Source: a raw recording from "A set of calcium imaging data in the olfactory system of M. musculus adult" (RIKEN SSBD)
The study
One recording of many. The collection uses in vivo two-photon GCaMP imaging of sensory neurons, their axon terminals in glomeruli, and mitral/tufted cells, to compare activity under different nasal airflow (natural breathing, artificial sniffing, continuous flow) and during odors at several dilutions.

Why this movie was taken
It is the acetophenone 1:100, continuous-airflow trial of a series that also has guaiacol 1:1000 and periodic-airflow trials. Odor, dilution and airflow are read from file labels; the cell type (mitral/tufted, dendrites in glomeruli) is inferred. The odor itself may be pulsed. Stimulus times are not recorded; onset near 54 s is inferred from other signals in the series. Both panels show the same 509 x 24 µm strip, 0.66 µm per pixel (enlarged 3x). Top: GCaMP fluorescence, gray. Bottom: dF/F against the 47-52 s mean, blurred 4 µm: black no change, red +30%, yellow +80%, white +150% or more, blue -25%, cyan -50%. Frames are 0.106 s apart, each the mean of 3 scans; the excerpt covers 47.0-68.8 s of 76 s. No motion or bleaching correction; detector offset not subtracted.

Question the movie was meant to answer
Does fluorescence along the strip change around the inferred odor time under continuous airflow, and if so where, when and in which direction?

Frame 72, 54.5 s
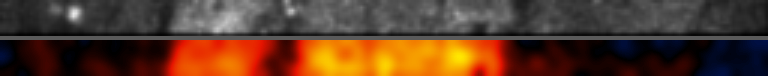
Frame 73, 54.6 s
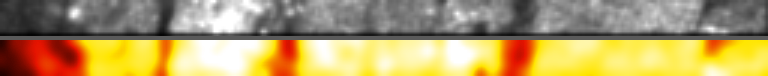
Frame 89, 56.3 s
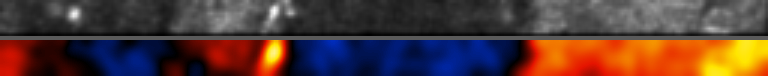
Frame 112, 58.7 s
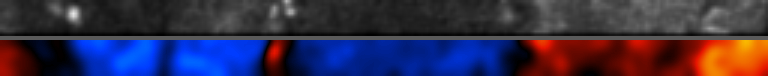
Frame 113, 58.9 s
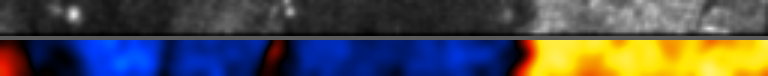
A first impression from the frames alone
Among the earliest responders, the middle stretch is excited once, then turns suppressed and ignores every later volley. Seen: the middle stretch leads at 54.5 s, reaches 100-150% at 54.6 s, crosses baseline near 55.7 s and then stays about 15% low with hardly a ripple while the far end bursts. Notes: guaiacol drives this stretch on every cycle, so it is able to follow. Inference: short latency with rapid shut-off would fit high-affinity sensory input that adapts or enters depolarization block at 1:100, or strong recruited inhibition that cancels later volleys.

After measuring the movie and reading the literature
Odor input zone fires briefly, then goes quiet
In one mouse's smell center, in 2 of 2 trials with strong acetophenone, one zone among the first to respond was strongly active for one or two odor pulses and then stayed below its resting level, while some neighboring zones kept responding to every pulse.

Untested first: sensory input was not imaged, inhibition was not blocked, and no other acetophenone dilution was available. The cause is therefore open. What follows is one zone in one field, in 2 of 2 acetophenone trials.

Seen: in both trials, other zones pulse about every 0.6 s from about 54.4 to 60.3 s, so the odor is evidently pulsed (inference; no stimulus trace). The middle zone rises first by about a frame or less, peaks as high as on its first guaiacol pulse, shows at most a weak second response, and by 55.7 s is below baseline, where it stays to the end of the excerpt. All 18 of 18 blocks across the zone do this in each trial. Its pulse-locked ripple is 0.04, at or slightly above the noise ceiling, against 1.7 in the far zone; the same measurement recovers an injected ripple of 0.2.

In 2 of 2 guaiacol continuous trials the zone follows every pulse, and in 2 of 2 periodic trials it follows plain air cycles. It is able to report pulses.

Could processing produce it? Averaging three scans leaves nearly six frames per pulse, so it cannot hide pulses in one zone only. Display offset compresses depth: about -15% in color, -26 to -39% in gray. Baseline drift within 47-54 s is 1% or less in these trials. The excerpt hides what happens after 68.8 s. A bright spot dims 13-14% late in these trials, so a little of the low level may be shared decline.

Against my earlier reading: the zone is not quite at its floor during the pulses, and its level then is only about 10% below its rest in guaiacol continuous trials. The far zone is strongly active only with acetophenone, which suits inhibition. The lead is also seen with guaiacol, so high affinity is not supported. Two other zones also fade, over about 3 and 8 pulses, so the middle is the extreme of a graded set.

I favor failing sensory input (about 0.5), because the low state outlasts the pulses and because higher concentration is known to turn pulse-locked glutamate input into adapting input (PMC8059884). Recruited inhibition is close behind (about 0.35; PMC11908152). Depolarization block in the imaged cells is unlikely, since their calcium falls.

The source paper could not be opened. Rapid adaptation of strongly driven glomeruli is known; what is left is a clean, extreme, odor-specific example needing more animals, terminal or glutamate imaging, and GABA block.

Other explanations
1) Inhibition recruited by other glomeruli or locally (about 0.35, raised). For: far zone is strongly active only with acetophenone; imaging and modeling attribute high-concentration loss in sensitive glomeruli to inhibition (PMC11908152); output can adapt while input is stable (PMC8474650). Against, weakly: silence persists more than 8 s after pulses end; strong end-zone activity under guaiacol does not silence the middle. Needed: GABA block.
2) Transmitter depletion or GABA-B presynaptic inhibition (about 0.08). GABA-B block raises second-inhalation input but mitral/tufted suppression persists (PMC8578712). Guaiacol at the same pulse rate gives no run-down.
3) Depolarization block of mitral/tufted cells (about 0.05): should hold dendritic calcium high; it falls below baseline (inference).
4) Bleaching, focus or movement (about 0.02 for the collapse): could deepen the late level (bright spot) but not remove pulses in one zone while others keep them.

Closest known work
Nearest, passages opened: PMC8059884. Glutamate input to mitral/tufted dendrites is pulse-locked at low concentration and highly adapting at higher; the most sensitive glomerulus adapts more at 1:10; biphasic responses in 3.5% of pairs. Same: early adaptation of strongly driven glomeruli, diversity in one field. Differs: here calcium, acetophenone pulses on continuous airflow. Left as new: near-total loss of pulse-following within two pulses, with suppression lasting more than 8 s, in one zone that follows another odor.
PMC11908152 (opened): non-monotonic concentration responses in sensitive glomeruli, attributed to inhibition; not pulse by pulse.
PMC8474650 (opened): output adapts with stable input; 3 s odors at 6 s intervals.
PMC8578712 (opened): pharmacology of glutamate adaptation and suppression.
PMC3027679 (opened): continuous airflow gives no slow rhythm in rat bulb; background.
PMC4585128 (abstract only): habituation after 30 s odor, attributed to reduced peripheral input.
PMC6666444, Lecoq et al. 2009 (not open; title seen): by title the nearest mechanism; content unchecked.

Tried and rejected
Drift, duplicate frames, saturation, bleaching as the cause. Real residual pulse-following: at or slightly above the noise ceiling, so not claimed. 'Earlier onset, earlier shut-off': x 210 rises before x 120 yet lasts longer. 'At its silent floor during the pulses': tested and withdrawn. Decay after the second volley is slower in the middle (about 0.4 s) than in the far zone after its last pulse (0.25-0.28 s), so the drive does not stop abruptly.

